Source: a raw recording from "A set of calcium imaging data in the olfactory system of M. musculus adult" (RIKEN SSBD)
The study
The dataset is in vivo two-photon calcium imaging of the adult mouse olfactory system, from sensory neurons to mitral/tufted (M/T) cells. It compares activity during nasal airflow and during odors at several dilutions.

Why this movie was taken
It is one trial of a concentration series with amyl acetate, ethyl hexanoate and blanks. This trial is amyl acetate 1:900 (inferred from the file label). The mouse is tracheotomized, with artificial sniffing, one cycle per 0.6 s (inferred). The indicator is GCaMP3 (brighter when calcium rises) in M/T cells, inferred to be their dendrites in glomeruli. Both panels show the same 501 x 24 µm strip, about 0.66 µm per displayed pixel. Top: fluorescence in gray, fixed contrast. Bottom: dF/F against the mean of 48-53 s, blurred by 4 µm: black no change, red +30%, yellow +80%, white +150% or more, blue -25%, cyan -50%. There are 198 frames, 0.111 s apart, each the mean of 3 scans, from 48.0 to 69.8 s of a 73 s recording. Stimulus and sniff times are not recorded; odor onset is inferred at about 55 s, its end is unknown. Motion, bleaching and detector offset are not corrected, and the strip shows only a thin slice of tissue.

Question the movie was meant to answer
Does calcium signal change along the strip during the trial and, if so, where, when, in which direction and for how long?

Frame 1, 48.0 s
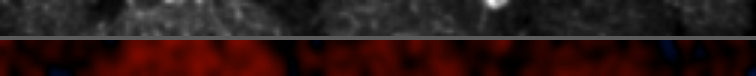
The strip crosses what is probably the glomerular layer of the olfactory bulb, where mitral and tufted (M/T) cells spread their apical tufts. From other work, sensory neurons expressing the same receptor converge on a glomerulus and release glutamate onto these tufts, while periglomerular and short-axon cells restrain both the input and the tufts. Odor can therefore excite some glomeruli and suppress others. Airflow alone can also drive sensory neurons, partly through mechanosensitivity, so tufts may be active at each artificial sniff without odor. This trial asks what amyl acetate adds to that background.

Before the inferred odor onset, GCaMP3 resolves finely textured neuropil domains, the most prominent about 110 µm wide, separated by dimmer gaps that are probably glomerular borders or vessels. A compact, very bright body with a thin process is perhaps a tufted cell soma or a thick dendrite cut across.

The tufts are not silent: calcium signal sits modestly above the 48-53 s mean, roughly 12% in the prominent domain and 2-7% in the others, with the gaps lower still. This domain-confined elevation suggests ongoing M/T activity, probably a sniff-locked or spontaneous peak. One frame cannot separate that from slow decay or bleaching across the baseline.

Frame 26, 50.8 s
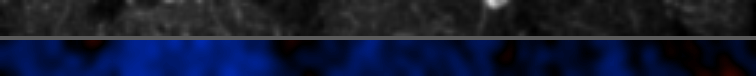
The M/T tufts are cycling around their resting calcium level rather than drifting. In the prominent domain calcium peaks about 10% above its mean and falls about 10% below it every 0.6 s, with troughs at 48.3, 48.9-49.0, 49.6, 50.1 and 50.8 s and a full recovery after each. Bleaching or slow decay therefore cannot explain the initial elevation.

The period matches the artificial sniff, so each breath is probably driving the tufts through airflow-activated sensory neurons, with calcium clearing between breaths. Sniff times are not recorded, so the link rests on this match, and slight axial movement could mimic part of it.

The domains are not fully in step. The first- and near-end territories move almost with the prominent one, but at 50.3 s it is already raised while the territories beyond the bright cell body are still about 5% low. Glomeruli may therefore differ in sniff phase or local inhibition. Any odor effect must outgrow or outlast these swings.

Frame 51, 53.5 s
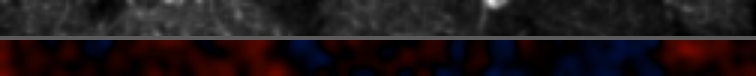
The M/T tufts keep the same sniff-paced rhythm, with no added response before the inferred odor onset. Calcium in the prominent domain rises and falls once every 0.60 s, at peaks such as 51.7 and 52.2 s and troughs such as 51.3 and 53.1 s, never more than about 13% from baseline. Its swing from trough to peak, roughly 22%, is the largest on the strip; the first territory beyond it swings about 12% and the far end about 8%. The regular period and constant size strengthen the sniff-locked reading.

The glomerular territory at the far end, beyond the bright cell body, keeps a different phase. It is low at 52.2 s while the prominent domain is high, then raised at 53.1 s while that domain is low, and across cycles it lags by about 0.2 s. The territories between them lag by less than 0.1 s. Tissue movement does not easily explain such domain-bounded timing; slower receptor input or local inhibition could, though neither is measured here.

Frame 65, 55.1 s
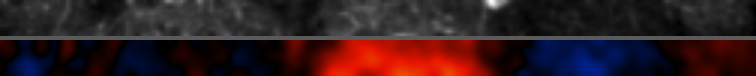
M/T tufts in the glomerulus between the prominent domain and the bright cell body have probably begun responding to amyl acetate. Their GCaMP3 signal was slightly below baseline at 54.9 s, near it at 55.0 s and about 30% above it by 55.1 s, across roughly 95 µm. One 0.6 s cycle earlier, at 54.5 s, the same domain was near its mean, and its sniff peaks have stayed below 10%, so ordinary sniff modulation does not explain this jump. The same fine processes brighten in place and the rise ends near the domain's borders, which argues against movement. Receptor neurons sensitive to this odor probably release enough glutamate here to depolarize the tufts and open calcium channels and NMDA receptors.

Elsewhere the sniff-like swings continue, with the far-end domain again opposing the prominent one at 54.1, 54.5 and 54.9 s. The territory just beyond the bright body is about 7% below baseline, no lower than at its sniff trough at 53.8 s, so nothing here shows odor suppression or lateral inhibition. Whether the excitation persists remains open.

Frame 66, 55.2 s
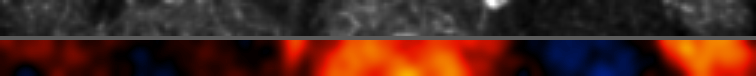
M/T tufts in a second glomerular territory, at the far end beyond the bright cell body, have now joined the probable amyl acetate response. Their GCaMP3 signal jumps from about 6% to about 40% above baseline within one 0.11 s frame, and beyond 50% in its core, well past their earlier sniff-like swings, and their fine processes brighten in place. The first responder is still climbing, from about 30% to roughly 43%, so its earlier jump was no single-frame fluctuation.

The lag of about one frame fits this territory's later sniff phase. Its receptor neurons perhaps have lower sensitivity or slower input, or local inhibition delays its tufts.

Recruitment is selective: the prominent domain stays near its mean although one of its 10% sniff peaks was due, and the territory between the two responders stays about 6% below baseline, within its usual sniff trough. That patchwork argues against a global brightness change. A narrow band bordering the first responder also rises about 20%, perhaps a separate dendrite or glomerular edge.

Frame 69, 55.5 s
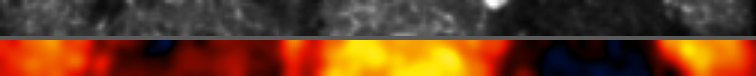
M/T tufts in a third territory, at the strip's near end beyond the prominent domain, are being recruited into the probable amyl acetate response. Their GCaMP3 signal leaves its sniff range at 55.3 s and climbs steadily from roughly 10% to over 40% above baseline between 55.2 and 55.5 s, with fine processes brightening in place. This slower ramp, starting after the other two, perhaps reflects less sensitive receptor neurons, slower receptor input or polysynaptic drive through external tufted cells.

The far-end tufts peak near 65% at 55.3 s and ease to about 50% by 55.5 s. The first responder slows near 50%, then climbs faster to about 75%. Its renewed rise comes close to one 0.6 s cycle after its first, so the next odor-laden sniff may be adding calcium before the last has cleared.

The prominent domain also changes, weakly: it holds about 11% above rest at 55.4-55.5 s, when a sniff trough of about -10% was due. Its tufts are probably receiving a little added drive that fills the pause between breaths. The territory between the responders stays within a few percent of rest, showing neither excitation nor suppression.

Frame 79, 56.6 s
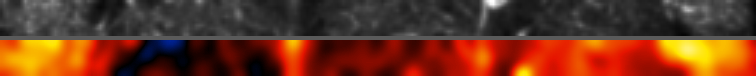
The M/T tufts now differ in how long they respond: the first responder falls back while its neighbours stay excited. Its GCaMP3 signal tops out near 84% at 55.6 s, drops to about 33% by 56.1 s, rebounds to 45% at 56.2 s and reaches roughly 16% by 56.6 s. Continued odor cannot be confirmed, but excitation elsewhere makes odor offset an unlikely sole cause. Periglomerular inhibition or receptor adaptation probably curtails this glomerulus.

The far-end tufts surge to about 90% at 55.8-55.9 s, with a core above 120%, ease to about 50% and rise again to nearly 80% at 56.4 s, one sniff later. Repeated odor-laden sniffs therefore probably sustain their calcium. The near-end territory holds at 50-60%.

The territory between the first two responders is recruited last, from rest at 55.6 s to nearly 30% by 55.9 s; it dips, then reaches about 37%. The prominent domain is briefly excited too: it never falls below rest, peaks at 15% and then 19%, above any sniff peak before odor, and returns to about 4% by 56.6 s.

The narrow band and the thin process by the bright body stay elevated as the first responder fades, so they probably belong to other dendrites.

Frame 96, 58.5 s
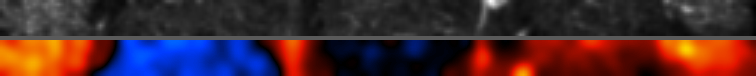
M/T tufts in the prominent domain, only briefly and weakly excited until now, are being suppressed below their resting calcium. GCaMP3 signal there is near its mean at 57.0 s, about 11% below by 57.3 s, and sinks almost steadily to roughly 20% below at 58.5 s. The drop outlasts two 0.6 s cycles and persists at 58.1 s, where a sniff peak was due, so it is no trough; the sniff swing itself has collapsed from about 22% to a few percent. The fine processes dim in place while neighbours stay excited, which argues against bleaching or movement. Loss of the rhythm suggests that airflow-driven receptor input is reduced: in other mice, M/T suppression nearly always came with less glutamate reaching the tufts (PMC8059884). Inhibition recruited by active glomeruli could add to it.

The first responder now swings between 17-28% at its peaks and zero or slightly below, consistent with sniff-locked input. Its earlier fall therefore partly reflected a trough, but successive peaks do shrink. Near-end tufts stay about 45-60% up; far-end and intermediate territories ease but remain excited, so odor drive probably continues.

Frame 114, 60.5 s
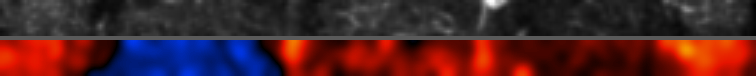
The M/T tufts have settled into two states: sniff-driven excitation in some glomeruli, sustained suppression in the prominent domain. Calcium in that domain stays about 15-23% below rest throughout, now for over 3 s, and its sniff swings remain about 5%, a quarter of their size before odor. Probably its receptor input is damped, by inhibition of the nerve terminals or because odor reduces the airflow drive. The slight easing to about -14% at 60.5 s falls on a sniff peak.

The first responder's rise to about 17% at 60.5 s is not renewed recruitment. It swings between that level and slightly below zero on a smooth 0.6 s cycle. Far-end tufts swing between about 25% and 55%, peaking roughly 0.15 s later, much as before odor; the intermediate territory follows at a similar lag. This supports glomerulus-specific sniff timing. The first responder's swings are only a little larger than its airflow rhythm, so most of its odor response has faded, though its sniff-driven input plainly has not.

Near-end tufts decline steadily, from about 47% to 25%, with little sniff modulation, consistent with slow adaptation or weakening odor drive.

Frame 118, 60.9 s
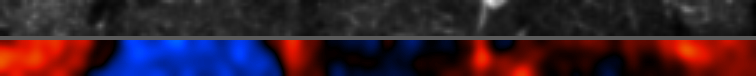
The M/T tufts pass through the falling half of one sniff cycle, and each glomerulus keeps its own timing. The first responder's calcium falls steadily from about 17% above rest at 60.5 s to rest by 60.8 s, then levels off. Far-end tufts instead climb to about 45% at 60.6-60.7 s before falling to roughly 20%, close to their last trough, and the intermediate territory follows more weakly. Because consecutive frames follow both phases, the lag of 0.1-0.2 s can now be seen within a single cycle. Slower receptor input or local inhibition remains a likely cause, and GCaMP3 kinetics probably smooth the swings.

Calcium in the prominent domain sinks from about -14% to -21%, falling alongside the first responder, so some airflow drive still reaches these suppressed tufts.

Near-end tufts hold near 25% with little modulation, perhaps because their excitation outlasts each sniff. No territory changes its odor response.

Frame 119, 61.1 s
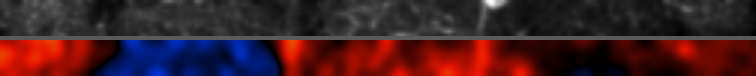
The M/T tufts enter the next sniff's rise. In the first responder, calcium climbs from about rest to nearly 20% above it within one frame, spreading across the glomerulus and brightening its fine processes in place. This comes one 0.6 s cycle after the 60.5 s peak and reaches a similar height, so it is renewed sniff-driven input, probably a synchronous burst of receptor glutamate, and not a new odor response.

The prominent domain moves with it, easing from about -19% to -11%, its shallowest level since suppression set in. This strengthens the view that airflow drive still reaches these suppressed tufts, although each sniff falls well short of lifting them to rest.

Far-end tufts instead keep falling, from about 20% to 12%, and the intermediate territory is close to rest, as their later phase predicts. The far-end level now lies below its previous troughs of 21-26%, so odor excitation there may be waning; the next peak will test this. Near-end tufts hold at about 25%.

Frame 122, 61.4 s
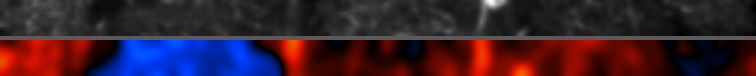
The M/T tufts at the strip's far end miss their expected sniff peak. A 0.6 s cycle after their 60.6-60.7 s peak, calcium should rise near 61.2-61.3 s, but it falls without a break from about 12% to rest by 61.4 s. This supports waning odor excitation, perhaps through adaptation, inhibition or less odor, although one missed peak cannot establish an end.

The intermediate territory instead climbs from near rest to about 18% by 61.3 s, then eases. That is roughly 0.1 s after the first responder, so sniff input still arrives here, and the two territories beyond the bright body now move oppositely.

The first responder drops from about 21% at 61.2 s to roughly 7%, while the prominent domain sinks from about -12% to -20%, so suppression persists at this sniff trough. Near-end tufts ease modestly to about 20%.

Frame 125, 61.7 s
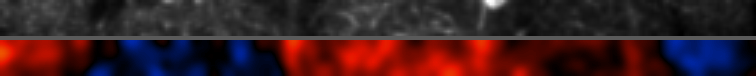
The prominent domain's M/T tufts are lifted further by a new sniff, while the far-end tufts lose the last of their excitation. Calcium in the prominent domain rises from about 20% below rest at 61.5 s to roughly 5% below by 61.7 s, patchily and within its borders. Its previous sniff peak, at 61.1 s, reached only about -11%, so airflow drive is probably regaining hold as inhibition weakens or odor leaves. The next trough will test whether suppression is ending.

This domain starts rising about one frame before the first responder, which stays near rest until 61.6 s, then jumps to about 22%, close to its last peak.

Far-end tufts slide to about 9% below rest. A cycle earlier they were still about 10% above, which strengthens the case that odor drive has faded there, although this low may be a sniff trough. Near-end tufts ease to about 15%, so excitation is now waning at both ends; odor offset is possible but unproven.

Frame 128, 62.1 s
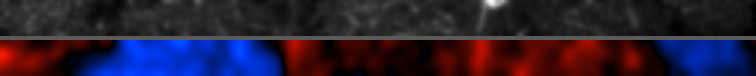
The prominent domain's M/T tufts remain suppressed between breaths: calcium falls from about 5% below rest at 61.7 s to 20% below by 62.1 s, the same floor as its last two troughs. What has grown is the sniff swing, from about 5% during the steady suppression to roughly 15%, so airflow drive probably lifts these tufts more at each peak while something still holds them down between peaks.

The first responder follows the same downstroke, from about 22% to 4%. The intermediate territory peaks slightly later, rising to about 14% by 61.9 s, so sniff input still arrives there.

Far-end tufts stay about 10% below rest through 61.8-61.9 s, when their next peak was due, and show no sniff rise at all. After two missed peaks, this is no simple trough. Their excitation has given way to reduced activity without a rhythm, perhaps post-excitatory inhibition or adapted receptor input. Near-end tufts ease from 15% to about 8%, consistent with waning odor drive, though offset remains unproven.

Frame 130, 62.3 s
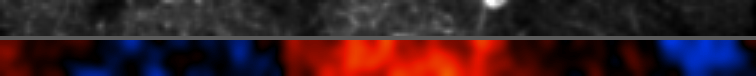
The first responder's M/T tufts receive a stronger sniff burst. Calcium stays near rest until 62.2 s, then rises to about 30% above it within one 0.11 s frame, brightening fine processes in place across the glomerulus. The timing, one 0.6 s cycle after the last peak, points to renewed sniff-driven receptor glutamate, but the two previous peaks reached only about 21-22% and this rise is still under way.

The prominent domain rises with it, from about -15% to -4%, as shallow as its last peak; its recent peaks run roughly -11, -5 and now -4%, while its troughs have stayed near -20%. Larger peaks in both domains suggest that shared inhibition is weakening or airflow drive is recovering, perhaps as odor clears. The next trough must show whether suppression has truly lifted.

Far-end tufts remain about 13% below rest, near-end tufts ease to about 4%, and the intermediate territory nears its trough, so this is no global brightening.

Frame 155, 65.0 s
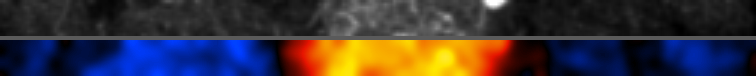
The first responder's M/T tufts build a second, larger wave of excitation one sniff at a time, while odor-excited tufts elsewhere have quieted. Successive sniff peaks reach about 49% at 62.4 s, 67% at 63.1, 80% at 63.6, 91% at 64.3 and 94% at 64.8 s, passing the first odor peak, and the troughs between them rise from about 20% at 62.7 s to 49% at 64.6 s. Each burst therefore adds calcium before the last has cleared, or rides on a growing depolarization. This could be an odor-off rebound as inhibition lifts, but odor offset is unrecorded and renewed receptor drive would look similar.

The prominent domain nearly reaches rest at its peaks, as at 64.2 s, but sinks to about -20% at every trough, so its suppression persists between breaths. The shared disinhibition suggested earlier now looks less likely: the first responder's climb is glomerulus-specific. Near-end and intermediate tufts reach their resting level by about 62.8 s, ending their excitation, and then swing slightly around or below it. Far-end tufts stay 10-14% below rest with almost no sniff rhythm.

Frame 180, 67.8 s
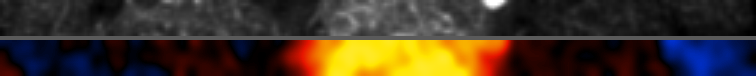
The first responder's M/T tufts hold a strong second excitation that rides on the sniff rhythm, now for more than 5 s. Calcium reaches about 92-94% above rest at five successive sniff peaks up to 67.3 s and about 80% at 67.8 s, and falls only to 50-55% between them, so it does not clear between breaths. The swing of about 40% is three times its size before odor, so receptor input has probably grown as well as the resting depolarization. Such persistence makes a brief odor-off rebound less likely. Renewed receptor drive or lasting relief from inhibition remains possible; perhaps a falling odor concentration excites this glomerulus better, as in M/T glomeruli whose responses shrink at higher concentrations (PMC11908152).

The prominent domain swings in step, from about -20% rising to -15% at troughs to rest or slightly above at peaks. That span approaches its pre-odor rhythm, so airflow drive has largely returned, although mean calcium stays a little low. The intermediate territory swings a few percent around rest, with one larger peak of 10% just after 67.8 s, and near-end tufts sit near or up to 10% below rest. Far-end tufts stay about 10% down with almost no rhythm, consistent with lasting inhibition or adaptation, though bleaching could contribute.

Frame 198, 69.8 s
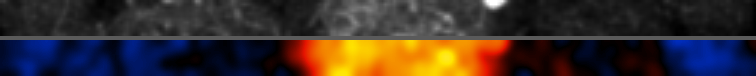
The first responder's M/T tufts keep their second excitation to the end of the movie, now about 7.5 s after it began. Calcium peaks at about 80-85% above rest at 68.5, 69.0 and 69.7 s and falls only to about 40-47% at 68.1, 68.8 and 69.4 s. These peaks are slightly below the 94% reached earlier but hold level, and the 66% of the last frame lies on a sniff's falling phase, so it does not show fading. Each sniff probably still delivers receptor glutamate to tufts that stay depolarized between breaths; residual odor, recovered receptors or lasting disinhibition cannot be separated here.

The prominent domain has largely recovered. Its sniff peaks climb to 5, 6 and 10% above rest and its troughs ease from -16 to -13%, so the swing of about 20% matches its rhythm before odor. It is already at rest at 69.5 s while the first responder is still climbing, which supports its slightly earlier sniff phase. Far-end tufts stay about 10% down with hardly any sniff rhythm, and near-end tufts 3-10% down with a rhythm, through lasting inhibition, adaptation or bleaching; loss of rhythm at the far end points to reduced input rather than bleaching alone.

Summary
Each glomerulus pools input from receptor neurons of one type (known from other work), and M/T tufts there combine that drive with local inhibition. Before the inferred odor onset, tuft calcium swung with a 0.60 s period, the probable sniff rhythm, by about 22% from trough to peak in the prominent domain, with the far-end glomerulus lagging by roughly 0.2 s. Amyl acetate probably then excited the first responder (55.1 s), far-end tufts (55.2 s), near-end tufts (55.3 s) and, later, the intermediate territory (about 55.8 s). The prominent domain was weakly excited for just over 1 s, then fell below rest from 57.0 s to about -20%, and its sniff swing collapsed to about 5%. That loss of rhythm points to reduced receptor input, with or without lateral inhibition.

The first responder's excitation had largely faded to sniff-sized swings by about 58 s. Far-end excitation collapsed from 60.8 s and was below rest, almost without rhythm, from 61.5 s; near-end and intermediate excitation ended near 62.8 s. From 62.3 s the first responder was excited again in a staircase of sniff bursts, reaching 94% and still swinging between about 45% and 80% at the end. The prominent domain's swings grew back from 61 s and were close to their pre-odor size and level by 69.8 s.

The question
Yes, calcium changes along the strip, in both directions and for different times. At 55.2 s the first responder and far-end tufts are excited while the prominent domain stays near its mean. At 60.9 s that domain is suppressed beside excited near-end tufts. By 62.1 s the far-end tufts have also dropped below rest, and at 69.8 s the first responder is strongly excited again. Excitation lasted about 3 s in the first responder, 6 s at the far end and 7 s in the near-end and intermediate territories; the prominent domain stayed below rest on average for about 11 s, recovering gradually; the second wave reached 7.5 s and had not ended.

The movie answers where, when and in which direction clearly, and duration for all but the second wave and the far-end drop. Attribution to odor is well supported although stimulus times are unrecorded: a blank trial of the same strip shows the sniff rhythm but none of these excitations and no loss of the prominent domain's swing. An amyl acetate trial labelled 1:8100 repeats the main events, with far-end collapse and second wave at nearly the same moments, so odor probably ended near 61 s. In the blank, slow shifts of about 5-12% also run from about 55.5 to 61.5 s, so small offsets alone cannot be credited to odor.

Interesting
1. The first responder was excited twice, the second time as strongly as the first and for longer, starting about 1.3 s after far-end excitation collapsed. Its sniff swings never disappeared in between, which argues against receptor neurons simply being silenced by strong odor. Inhibition may have lifted, or falling concentration may excite this glomerulus better; its first response was larger in the 1:8100 trial (about 130% against 84%), and M/T glomeruli that respond less at higher concentrations are common (PMC11908152). I am confident of the event, not the cause. Recording odor concentration, imaging receptor terminals and comparing repeated dilutions would test this.

2. The prominent domain was briefly excited, then suppressed while its sniff swings shrank, and then recovered. Inhibition may have acted on receptor terminals, or odor may have reduced the airflow drive; in other mice M/T suppression nearly always came with less glutamate input (PMC8059884). I am fairly sure of the pattern; detector offset makes the percentages too small. Imaging glutamate release, with and without GABA-B block, and stopping airflow could separate the causes.

3. Glomeruli kept different sniff phases with and without odor, and far-end tufts went from excited to about 10% below rest with their rhythm nearly abolished. The lag could reflect receptor kinetics or inhibition, and the reversal adaptation or post-excitatory inhibition. I am fairly sure of the lag, which also appears in the blank, and of the drop: the blank's far end finished only about 3% low and kept its rhythm, so bleaching explains little of it. Faster imaging with logged sniffs, varied sniff rates and repeated blanks would help.

